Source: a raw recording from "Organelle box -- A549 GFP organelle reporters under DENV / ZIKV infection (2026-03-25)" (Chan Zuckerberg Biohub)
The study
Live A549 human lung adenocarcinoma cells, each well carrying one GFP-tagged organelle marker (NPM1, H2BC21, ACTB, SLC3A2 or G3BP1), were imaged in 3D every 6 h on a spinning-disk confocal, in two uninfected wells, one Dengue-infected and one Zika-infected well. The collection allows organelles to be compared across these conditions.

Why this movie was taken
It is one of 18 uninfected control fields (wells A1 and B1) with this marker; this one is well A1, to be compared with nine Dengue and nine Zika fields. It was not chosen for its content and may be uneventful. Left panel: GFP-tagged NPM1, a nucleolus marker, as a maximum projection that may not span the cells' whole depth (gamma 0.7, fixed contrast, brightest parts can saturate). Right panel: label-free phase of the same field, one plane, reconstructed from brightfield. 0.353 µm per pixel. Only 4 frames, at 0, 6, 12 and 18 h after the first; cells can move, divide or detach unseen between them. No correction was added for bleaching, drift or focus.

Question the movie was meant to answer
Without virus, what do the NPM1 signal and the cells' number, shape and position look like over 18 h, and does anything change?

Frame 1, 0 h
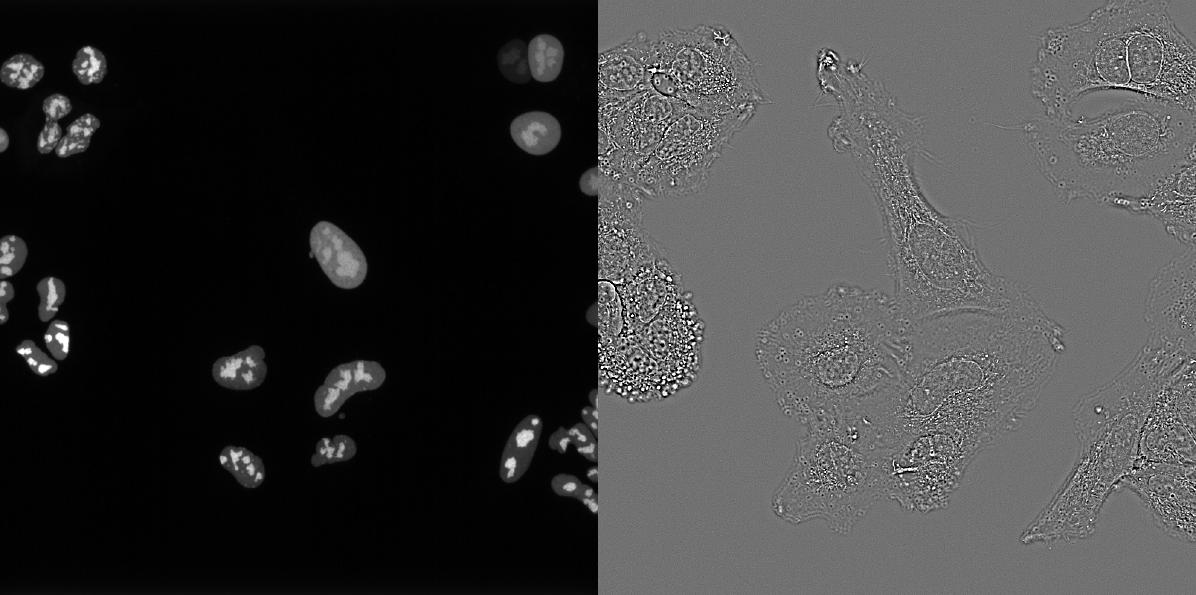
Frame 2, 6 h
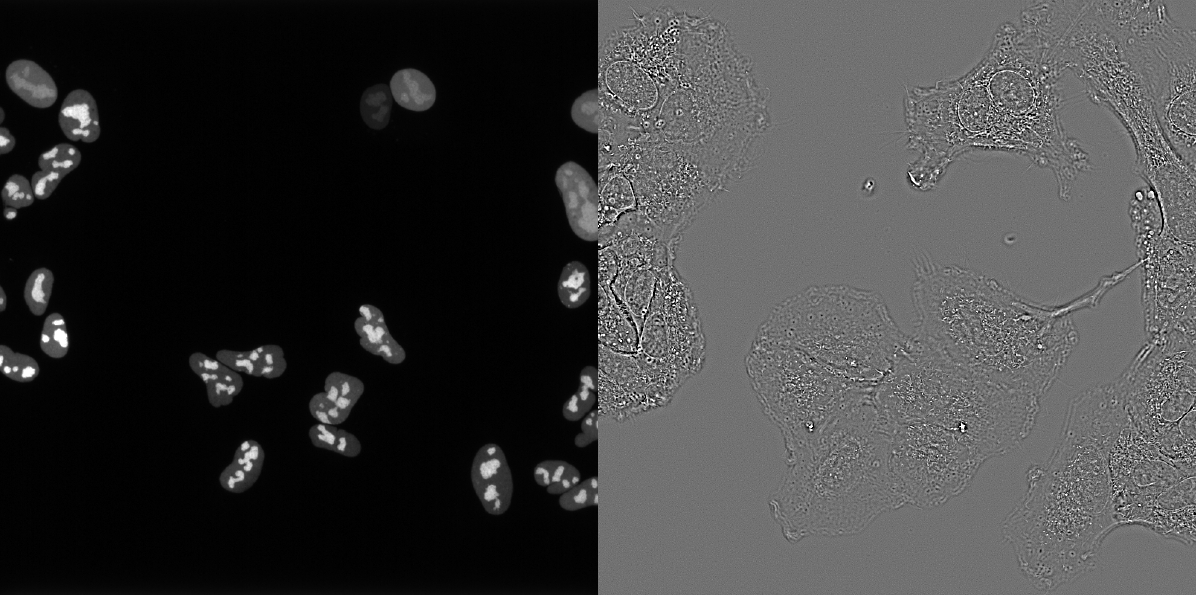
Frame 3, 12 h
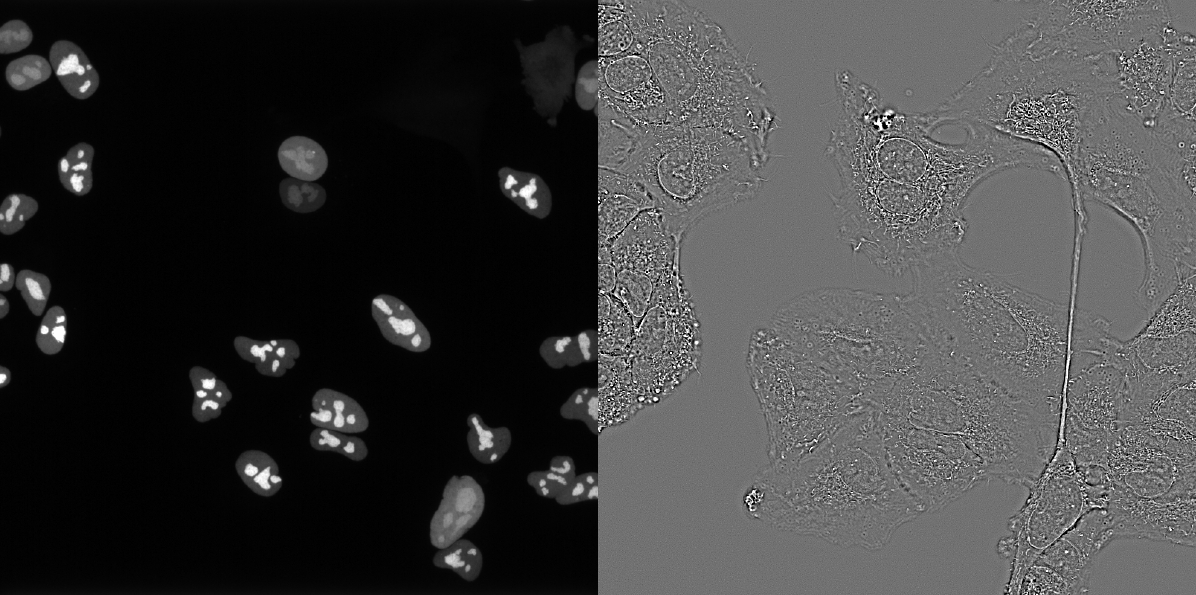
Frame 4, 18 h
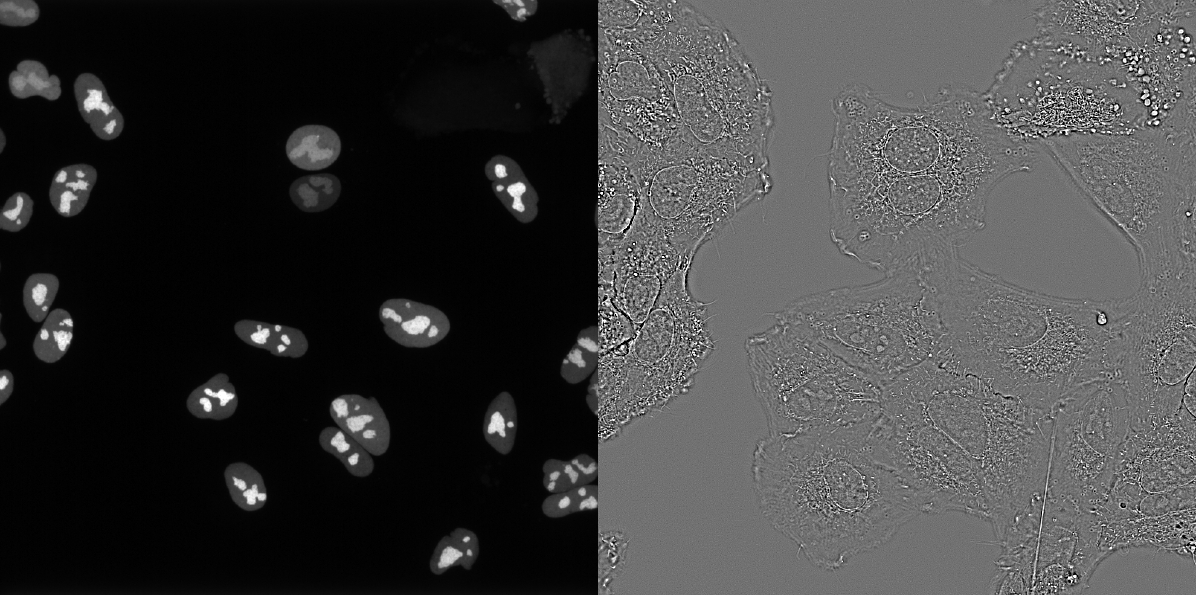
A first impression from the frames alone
Cell bodies with no visible nucleus fill with NPM1-GFP, then bleb, without virus. Seen: at 12 h and 18 h two cell-shaped areas carry dim, even GFP with neither a bright nucleus nor nucleoli. Phase shows round bodies studding their borders by 18 h. Known: NPM1 is normally imported and held in nuclei, and anucleate fragments can bleb. Inference: these may be cytoplasts that keep making or retaining NPM1 with nowhere to import it, or dying cells whose nuclei have leaked. A third reading is that the brighter body belongs to a cell whose nucleus is cut by the edge, because a nucleus with diffuse NPM1 lies right beside it at 12 h; even so, GFP throughout the cytoplasm would be abnormal. This could be mistaken for a viral effect in the infected wells.

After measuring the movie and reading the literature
Nucleus-free cell piece, seemingly torn off, gains nuclear protein
In one uninfected field of lung cancer cells, one piece with no visible nucleus, apparently left behind on a long thread by a moving cell, grew brighter over 6 h in a protein normally packed into the nucleus, and it then blebbed, as did a second nucleus-free neighbour whose brightness stayed level.

First, what is missing: no DNA stain, z-stack, untagged cells, translation block or frames between 6 h points. Absence of a nucleus, the tearing and the cause of the GFP rise are inferred, from one field and one traced event.

Nucleophosmin (NPM1) normally sits in nucleoli. Here two cell-shaped bodies hold it evenly throughout, with no nucleus visible in GFP or phase. Both are far above background and other cells' cytoplasm. The observation stands for 2 of 2, but only one gains GFP.

The dim body has a probable history. At 6 h an organelle-packed process without a nucleus, with almost no GFP, stretches from a large nucleus near the right edge. At 12 h that nucleus is gone from there; an organelle mass remains, joined by a thread of about 105 µm to a nucleated cell below. That nucleus, large and with low nucleolar contrast, resembles the one at 0 and 6 h; among 18 low-contrast detections these three are the largest. The link needs 15-20 µm/h. By 18 h it has left the field and a loose thread remains. Inference: the cell moved on and left part of itself.

GFP in that part rose from near-cytoplasmic at 6 h. From 12 to 18 h its summed signal doubled, local brightness rising 1.4-1.6 fold and area 27%, while four nuclei changed by 20% or less. Along the thread GFP is highest at the body and zero near the nucleus, in two measurements; a loose thread shows none. The values are below one grey level. This fits NPM1 made in the body and removed at the nucleus, but that is untested.

Could processing have made it? Fixed contrast and matching phase edges exclude display effects. A maximum projection may hide a nucleus outside its span, and its brightness depends on thickness in thin layers, so the size of the rise is uncertain.

The bright body is flat (34.8k then 36.0k), near the concentration of mitotic cells. It may be an older cytoplast, an anucleate product of division or a dying cell.

Mitosis is the main rival generally: in 4 of 5 other movies diffuse-GFP cells are visibly mitotic or newly divided. Here no chromosomes, spindle or re-formed nucleus appear. No other movie shows a clear second case (0 of 5; two undecided).

Both bodies are studded with blebs at 18 h, as anucleate fragments cut from Dictyostelium and leukocytes are (PMC4552846, a check, the nearest paper opened), or as dying cells may be. What remains new is one apparent spontaneous case in tumour epithelium with a nucleolar protein as readout. The record says nothing of it. Frequent frames with a DNA dye and a translation inhibitor would decide.

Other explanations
1. Mitosis (NPM1 disperses). Most diffuse-GFP cells in other movies are this: metaphase, telophase pairs, speckled re-forming nuclei. For: bright body's level is near mitotic and has a dark centre at 12 h. Against: no chromosomes or spindle in phase, no nucleus 6 h later. Bright about 10%, dim <3% (about tenfold dimmer).
2. Dying cell with leaked nucleus. For: late blebbing, and the flat bright level (nothing made). Against: no nuclear remnant in phase; organelle texture kept; the dim body lies where a nucleated cell's process was. A dead cell in a Dengue field looks globular and broken. Bright about 25%, dim about 7%.
3. Nucleus out of plane or cut by the edge. The cell beside the bright body has its own outline and near-normal surroundings (median 5, against 3-4). About 8%.
4. Change of thickness. In a layer thinner than the optical section, contraction raises maximum-projection brightness. For: the body may have rounded while blebbing. Against: its area grew 27%. As the main cause of the 12-18 h rise: about 15%; it would not explain 6 to 12 h easily.
5. Autofluorescence of stressed cytoplasm. Against: GFP is even, whereas debris in a Zika field is punctate; no untagged control. Dim about 10%, bright <3%.
6. Transfer of GFP from the bright body. Against: steep step between them (7-10 to 25-35 grey); the dim body was already raised at 12 h. About 7%.
7. Glare, drift, display. Edges match phase; fixed contrast. <2%.

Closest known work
Nearest, PMC4552846 (opened in passages): Dictyostelium cells, and by its abstract leukocytes, cut with a microneedle; anucleate fragments bleb while nucleate parts migrate on. It also happens when only the cytoplasmic connection is blocked. Same: blebbing nucleus-free part, departing nucleated part. Differs: surgical, fast blebbing, no nuclear protein followed.
PMC7500557 (opened in passages): cytoplasts of REF52 and HT1080 made by drug and centrifuge; spread and mechanically intact hours later. Differs: artificial, no nuclear-protein readout.
PMC12341899 (opened in passages): micromanipulated Amoeba cytoplasts migrate. Differs: organism and question.
PMC11312075 (opened in passages): NPM1 review; mitotic detachment from nucleoli. Nothing on anucleate cells in the passages read.
PMC13105093 (abstract only, not opened): neutrophil cytoplasts after vital NETosis, a natural route.
Left as new: one apparent spontaneous case in an epithelial tumour line with a nucleolar protein rising in the piece. Translation in cytoplasts is textbook knowledge, recalled and not retrieved.

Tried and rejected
Against my reading: the bright body does not rise (+3%), so only 1 of 2 bodies gains GFP; no clear second case in 5 other movies; part of the dim body's doubling is area (27%), local brightness rises only 1.4-1.6 fold; the tether signal is under one grey level; one short stretch of another tether at 6 h reached +0.27 (SE 0.12); the large nucleus is edge-cut at 6 h.
Withdrawn: a 28% fall of the bright body came from a background region containing a nucleus and a mask that clipped pixels; the corrected total is flat.
Unusable controls: cell-edge ridges and shifted lines running beside bright nuclei (large negative or positive values).
Survey for dim bodies in six movies checked by eye: mostly mitotic, post-mitotic, nuclear halo or debris. Two dim bodies (uninfected2_8 frame 2, left edge; uninfected2_2 frame 4, bottom edge) undecided.
No virus comparison from one field each. DENV_0 lacks GFP and was not opened. Ten searches are a limited look at print.

